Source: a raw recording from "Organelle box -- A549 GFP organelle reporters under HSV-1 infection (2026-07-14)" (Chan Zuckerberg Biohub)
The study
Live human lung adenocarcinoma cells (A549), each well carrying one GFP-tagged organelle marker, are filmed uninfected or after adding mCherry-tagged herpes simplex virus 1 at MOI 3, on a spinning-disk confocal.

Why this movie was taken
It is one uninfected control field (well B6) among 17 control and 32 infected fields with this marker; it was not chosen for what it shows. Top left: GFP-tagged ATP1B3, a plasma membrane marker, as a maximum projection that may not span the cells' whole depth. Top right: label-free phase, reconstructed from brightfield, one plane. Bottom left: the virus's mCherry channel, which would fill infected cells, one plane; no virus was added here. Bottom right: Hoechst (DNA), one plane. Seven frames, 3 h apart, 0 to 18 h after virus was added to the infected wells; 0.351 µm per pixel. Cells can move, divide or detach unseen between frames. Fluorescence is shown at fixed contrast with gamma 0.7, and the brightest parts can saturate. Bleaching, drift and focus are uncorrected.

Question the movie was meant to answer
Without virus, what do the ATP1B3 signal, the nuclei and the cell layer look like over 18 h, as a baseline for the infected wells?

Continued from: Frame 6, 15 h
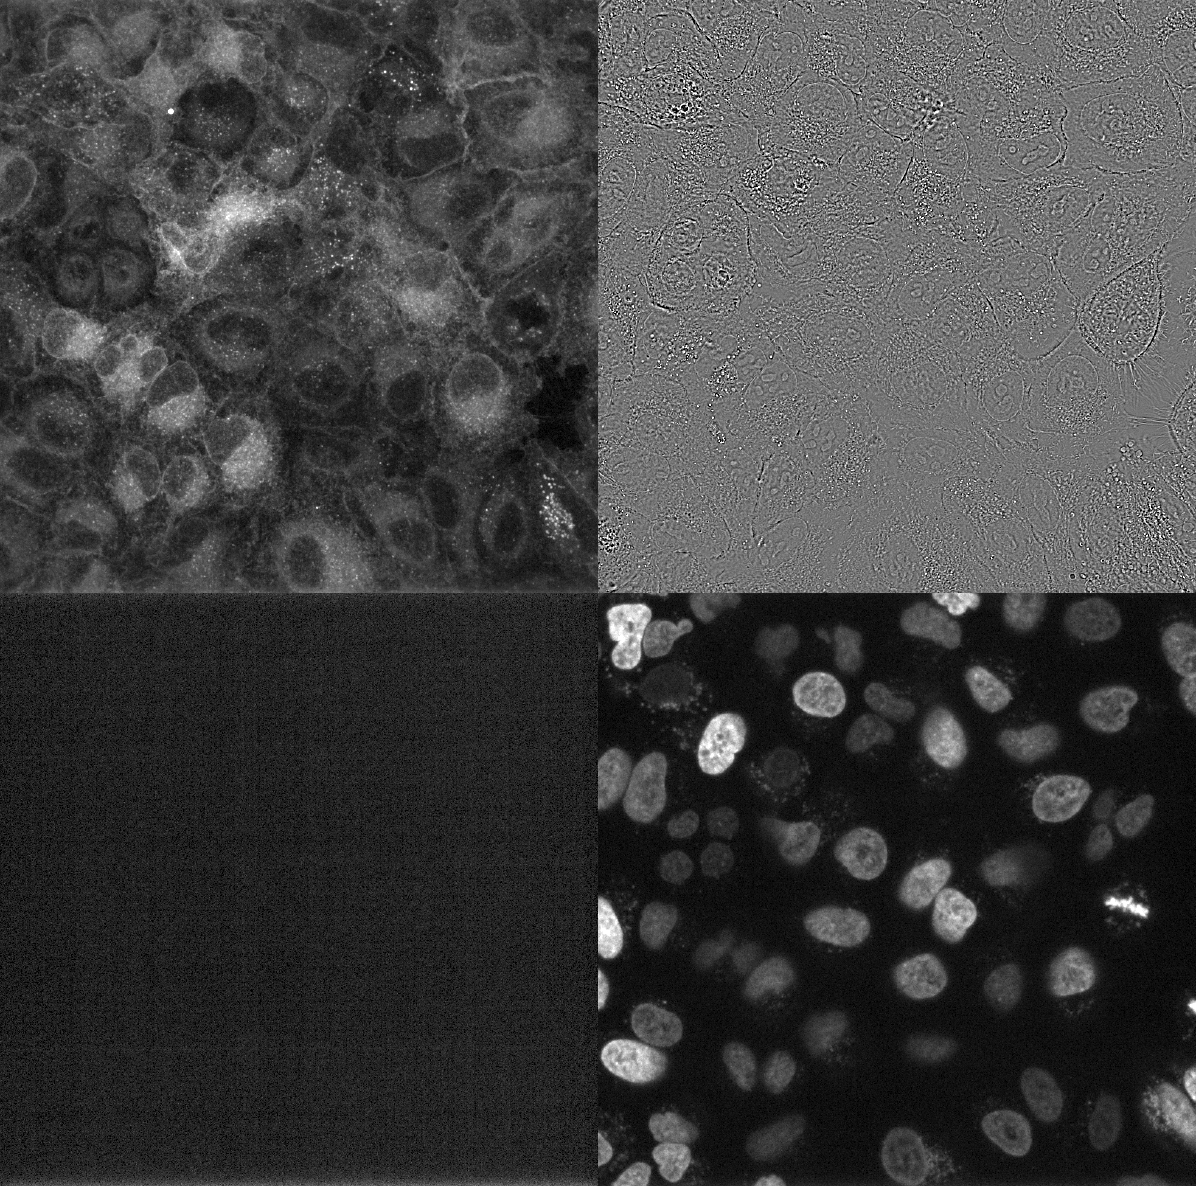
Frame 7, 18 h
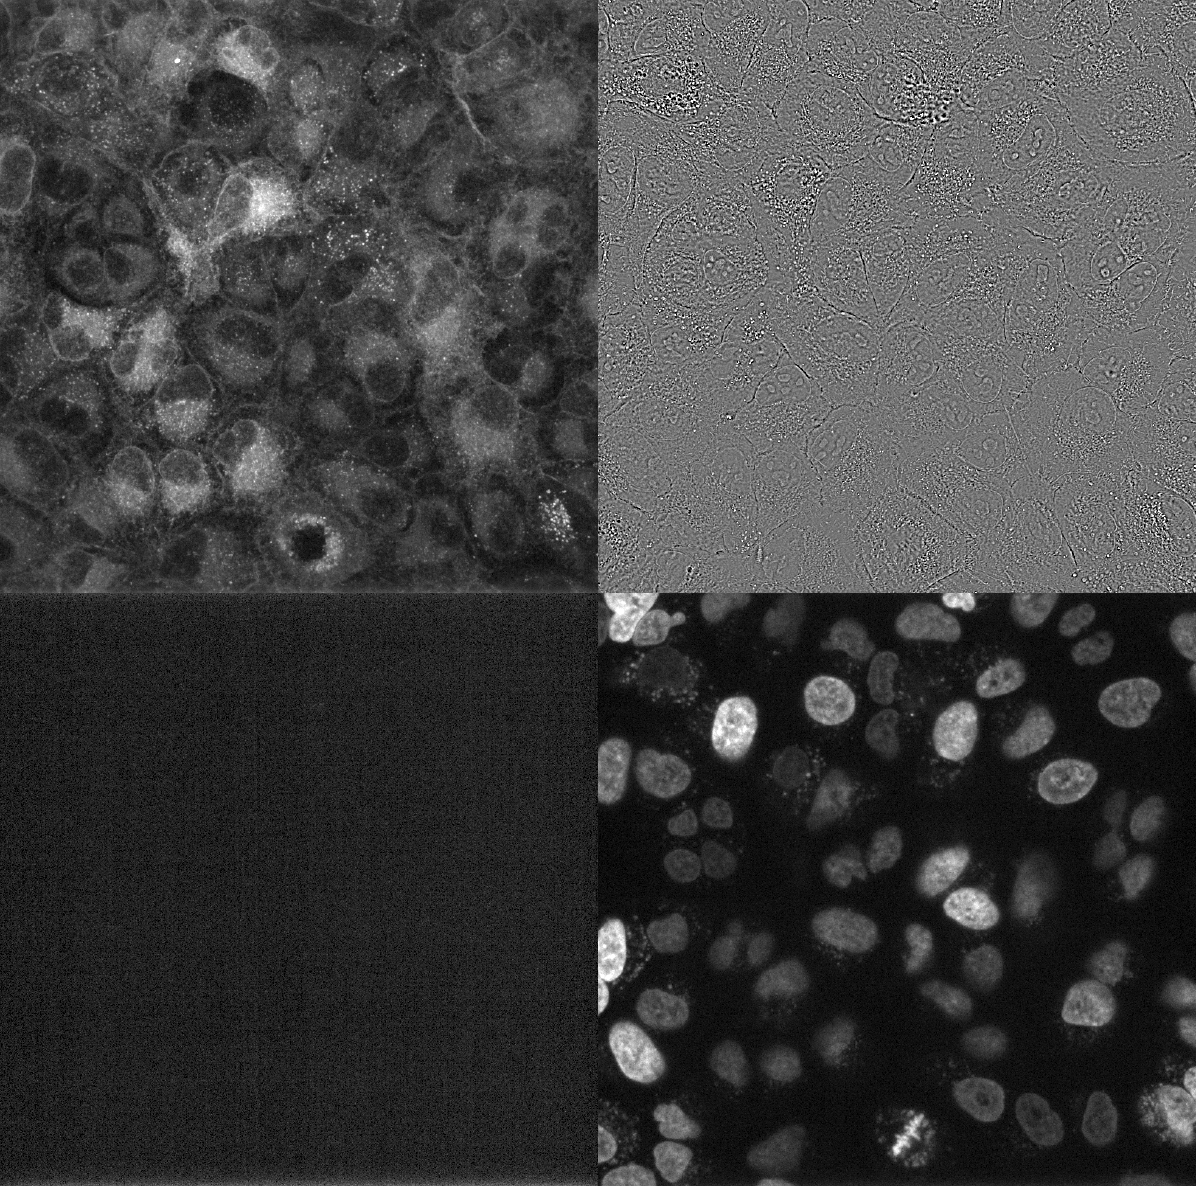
Division still dominates the sheet, which has gone from about 47 nuclei at 0 h to just over 70. The right-hand metaphase plate has given way to two nuclei on opposite sides of its former position, as expected from anaphase and cytokinesis. The adjacent ATP1B3-free gap has closed, probably as the daughters and neighbours respread, which supports rounding as its cause. The condensed chromatin at the right edge has likewise become two nuclei, probably daughters. Single interphase nuclei at centre, lower centre and upper right are also now pairs; one central daughter is notched, perhaps from incomplete reassembly or a segregation error.

At the bottom, an interphase cell has entered mitosis. Its chromosomes form a ragged plate, perhaps still aligning, and internal ATP1B3 membranes ring a dark centre, probably excluded by spindle and chromosomes. Hoechst puncta surround its plate and now lie beside many interphase nuclei, several times more numerous than at 0 h.

The four-nucleus group persists within one rounded phase outline, although each nucleus keeps its own ATP1B3 halo and a sharp line separates the lower pair, so one, two or more cells could be present. The three-nucleus cell, the multilobed daughter at left and the necked bud also persist, so these are lasting defects rather than early reassembly. mCherry stays absent. Multinucleation, nuclear deformities and transient gaps therefore arise without virus and cannot alone indicate infection.

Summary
This A549 sheet maintained itself by spreading, dividing and clearing a dying cell. At 0 h, ATP1B3 outlined borders and ruffled margins, with puncta and diffuse surface signal inside them. Gaps fell from about 5% of the field at 0 h to 1% at 3 h and closed by 9 h, probably by lamellipodial migration. A cell with beaded DNA at 0 h, probably apoptotic, shrank to a small remnant by 6 h; engulfment and shedding were not resolved.

Mitosis first became visible at 9 h, as prometaphase-like chromosomes and a compact daughter pair. More pairs followed at 12, 15 and 18 h, and nuclei rose from about 47 to just over 70. A metaphase cell at 15 h had pulled in beside a new gap; by 18 h it had been replaced by two nuclei and the gap had closed, consistent with rounding and respreading. Another cell was in mitosis at 18 h. Some divisions were abnormal: a binucleate cell held two nuclei through 12 h and four from 15 h, the 9 h prometaphase cell became a cell with three nuclei, and one daughter at left stayed multilobed. ATP1B3 borders grew less distinct, mostly by 6 h, while its perinuclear signal kept a steady ratio to that over the nuclei.

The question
The movie answers partly. Without virus, the sheet seals its gaps (0–9 h), divides repeatedly (9–18 h) and remains nearly continuous, apart from a transient gap at 15 h. Two other control fields, starting much sparser, also filled in, one completely and one to about 4% gap. Most nuclei stay oval and textured, but small pairs, dim nuclei, buds and multinucleation occur. ATP1B3 stays at many borders, in puncta and around nuclei (about 1.3–1.4 times the signal over nuclei throughout), and its mean falls about 15% overall. No mCherry-positive cell appears in any frame. In one infected field, by contrast, mCherry-filled cells appeared from 6 h, gaps widened to about half the field and mean ATP1B3 fell by about three quarters. Focus and bleaching limit intensity and nuclear-size baselines, 3 h spacing hides most mitoses, and one field cannot give typical rates; the other controls are needed.

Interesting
1. Abnormal divisions produced two multinucleate groups: two nuclei became four between 12 and 15 h, and a prometaphase cell crossed by two ATP1B3 lines at 12 h held three nuclei in one cytoplasm from 15 h. Mitosis is likely in both; multipolar spindles or failed cytokinesis are less certain, and the four nuclei may not share one cytoplasm. In other airway epithelial cells, binucleate cells divide in bipolar or multipolar fashion (PMC5355243). Histone and membrane reporters filmed every few minutes would test this.

2. Cytoplasmic Hoechst puncta became several times more numerous by 18 h, and in some cells they surround a very dim nucleus. In one such cell at upper left they partly overlap ATP1B3 puncta, and in the bottom cell puncta beside the nucleus at 15 h surround the chromosomes at 18 h. Both fit mobile endolysosomes that trap dye, although autofluorescence or cytoplasmic DNA is possible. ABCG2 efflux might dim the nuclei: A549 cells contain a low-Hoechst side population with raised ABCG2 transcript (PMC2234429). One other field of this well showed the same rise but a field of another well did not, so it is not a general baseline. LysoTracker, DNA antibody and an ABCG2 inhibitor would separate these.

3. ATP1B3 borders lost contrast as gaps closed, here and in two other control fields, but gained it in the infected field as cells pulled apart. Loss of ruffled free edges or thinner overlapping contacts could explain the control trend; confidence is low because focus changed. Surface labelling and full z-stacks at controlled densities would test it.

